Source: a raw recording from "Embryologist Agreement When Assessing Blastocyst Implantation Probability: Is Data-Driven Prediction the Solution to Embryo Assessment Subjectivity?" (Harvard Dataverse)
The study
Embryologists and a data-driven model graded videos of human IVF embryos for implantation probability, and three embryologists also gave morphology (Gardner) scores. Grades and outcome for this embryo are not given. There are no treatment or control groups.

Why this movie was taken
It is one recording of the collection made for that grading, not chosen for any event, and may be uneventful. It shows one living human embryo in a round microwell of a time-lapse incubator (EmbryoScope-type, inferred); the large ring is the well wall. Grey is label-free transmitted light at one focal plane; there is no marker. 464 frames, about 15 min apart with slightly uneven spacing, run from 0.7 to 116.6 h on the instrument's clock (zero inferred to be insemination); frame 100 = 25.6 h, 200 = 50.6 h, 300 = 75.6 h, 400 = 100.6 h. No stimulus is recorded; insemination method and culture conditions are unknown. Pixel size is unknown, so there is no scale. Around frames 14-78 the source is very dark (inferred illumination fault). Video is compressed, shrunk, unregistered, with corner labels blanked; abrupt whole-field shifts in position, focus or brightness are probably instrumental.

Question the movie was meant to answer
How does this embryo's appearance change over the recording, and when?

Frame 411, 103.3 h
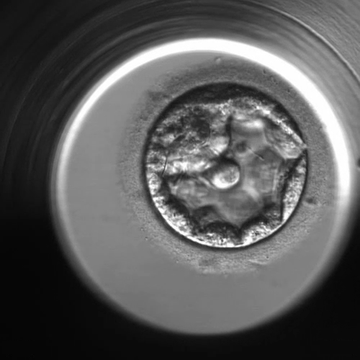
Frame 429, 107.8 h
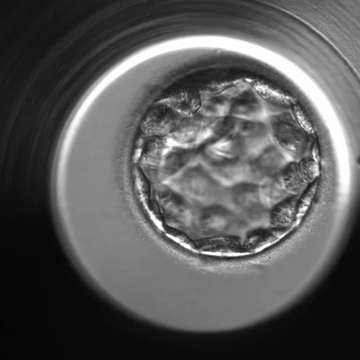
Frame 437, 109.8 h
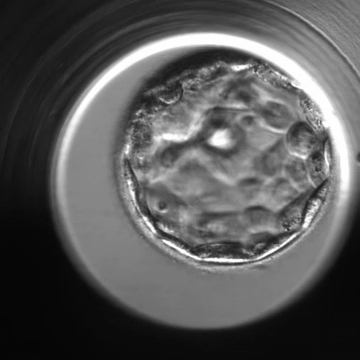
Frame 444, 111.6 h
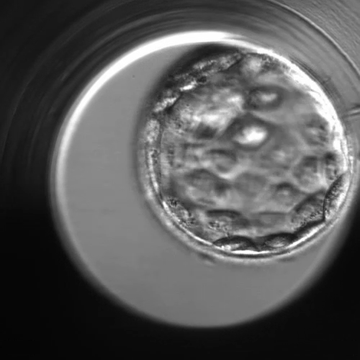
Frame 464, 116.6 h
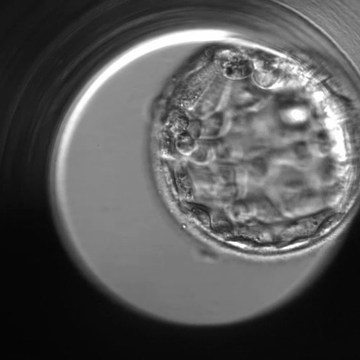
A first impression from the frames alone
Wall cells gather near a probable hatching body, with a second cluster joined by elongated strips. Seen: sharply bordered cells gather at the wall from 113.8 h, and a small body lies outside the zona from 115.3 h. At 116.6 h there appear to be two sites of rounded cells, one beside the emerging body and one farther round the wall, with elongated clear strips or borders between them. Inference: trophectoderm may be pulled toward a breach through a tension-bearing sheet, with the second cluster acting as an anchor or another contraction focus. Rolling may have brought an existing inner cell mass and folded wall into focus instead.

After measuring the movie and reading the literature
Probable early hatching; second cluster remains ambiguous
Near the end of one embryo's recording a small body appears just outside the shell beside rounded outer cells, probably the start of hatching, but no pulling of cells toward that spot was shown and a second cluster appears as the embryo rolls.

The tests that would decide the proposed mechanism are missing or failed. Tension needs actomyosin imaging or laser cuts. Continuity through a hole needs other focal planes. A flow of cells toward the exit was tested, but the method could not recover a known 1 px pull added to real frames. This is one event in one embryo.

A human blastocyst must escape its shell, the zona pellucida, to implant. What is seen here is a small blurred body beside the left shell in 6 of 6 frames from 115.3 h and in none of the ten before; a second fit agrees on the onset. About five rounded cells lie against the wall there, and granular material reaches the depth of the shell (by eye). As the body appears, the left wall changes more than the top or bottom wall. The start of hatching is the likeliest explanation, about 75%. Against it, the shell's texture does not change specifically at the site, and the body could have drifted into focus.

Whether cells gathered first is unclear. Rounded cells are visible about 1.5 h earlier, but they come into view at the end of a rolling period, when the interior's frame-to-frame correlation fell as low as 0.29 while the well background stayed at 0.99-1.00; the interior was still changing in 454-456. Two of two tracked cells moved no more than 3 px over the steadier frames, which neither shows nor excludes gathering.

The second cluster is ambiguous. It first appears at frame 462 as the embryo rolls, in a region already holding a blurred bright mass, so the inner cell mass or nearby wall turning into focus is favoured, about 65%. Against that, its sharpness relative to the lower wall rises mainly in the next two frames, 0.67 to 0.99, including one with no in-plane turn. The strips between the sites are visible and are probably stretched flat cells or their borders; their tension is untested.

By eye none of the three other movies shows an outside body, and the automatic detector failed on the two where it was tried, so repetition is untested. Frames were not projected or averaged, but a single unregistered plane can make clusters appear on rolling.

The record does not mention the event and the paper could not be read. The nearest opened work, PMC5572699, already implicates contractile actin in human and mouse hatching. What remains new is only an unproved two-site arrangement, so interest is low.

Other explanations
1) Tension-bearing sheet with a second focus (about 7%). FOR: strips join the two sites in 462-464; the second site keeps sharpening after the roll; contractile actin is implicated in hatching (PMC5572699). AGAINST: the second site's onset coincides with a roll. Flow toward the site was not detected, but that test failed its control on real frame pairs. Tension itself needs markers or laser cuts and cannot be tested here.
2) An already present outside body drifted or rolled into focus (about 15%). FOR: one plane, blurred body, rolling before and after. AGAINST: 459 falls where zona texture turns by at most 1 degree per step, and left and bottom sharpness barely change at 458-459 (7.71 to 7.96; 7.67 to 7.77). Out-of-plane roll is not excluded.
3) Unattached debris (about 5%). AGAINST: 0 of 10 earlier frames, and it stays within about 20 degrees of the rounded cells. Attachment is not traced.
4) Dying or excluded cells contribute to either cluster (about 15%, can coexist). FOR: some rounded cells at 464 are dark and granular. No viability marker.
5) Stage shift or splice (below 2%). AGAINST: fixed background correlation 0.99-1.00.

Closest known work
Nearest opened: PMC5572699: radial actin filaments in human and mouse trophectoderm; AmotL2 loss (mouse) or blebbistatin (mouse and human) leaves blastocysts stuck mid-hatching. Same: a contractile epithelium is implicated in hatching. Differs: fixed staining and perturbation; the passages read do not describe live gathering or two foci. Left as new: only the unproved arrangement of two rounded-cell sites joined by strips in one embryo.
PMC5383253 (opened): mouse time-lapse of 8-shaped hatching near or far from the inner cell mass. Same: small local exit. Differs: mouse, later stage.
PMC9366165 (opened): cytoplasmic strings between inner cell mass and mural trophectoderm in human time-lapse. Same: strand-like links. Differs: these strips look like cell bodies or borders along the wall.
PMC5911372 (opened, keyword passages only): mouse hatching dynamics; nothing on clustering in what was returned.
PMC7015891, PMC4682972, PMC12167215, PMC10366360: listings only, not opened.

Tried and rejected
Raw outside-annulus deviation: null contaminated near the well wall, replaced by a fit-subtracted measure. Block-matching convergence: failed its control on a real frame pair. Zona-band correlation as a breach test: no site-specific drop. Detector on JGCP_396 and PQSD_1461: unusable because of debris and failed fits. Circle fits unstable before 444, so size change was not measured. Granule and lens tracks dropped to correlations of 0.35-0.61 and were not used. Correction to the first version: the bump was listed from 458; printed values show it from 459. Cell counts are by eye, with no count on other arcs. Literature searches on gathering at the hole found no direct description.
Could processing cause it? There is no projection or averaging of the frames; the source is one plane, compressed and shrunk, and unregistered. These could blur fine borders and hide continuity, and a single plane could create apparent clusters when the embryo rolls. They would not be expected to create a body persisting for six frames.

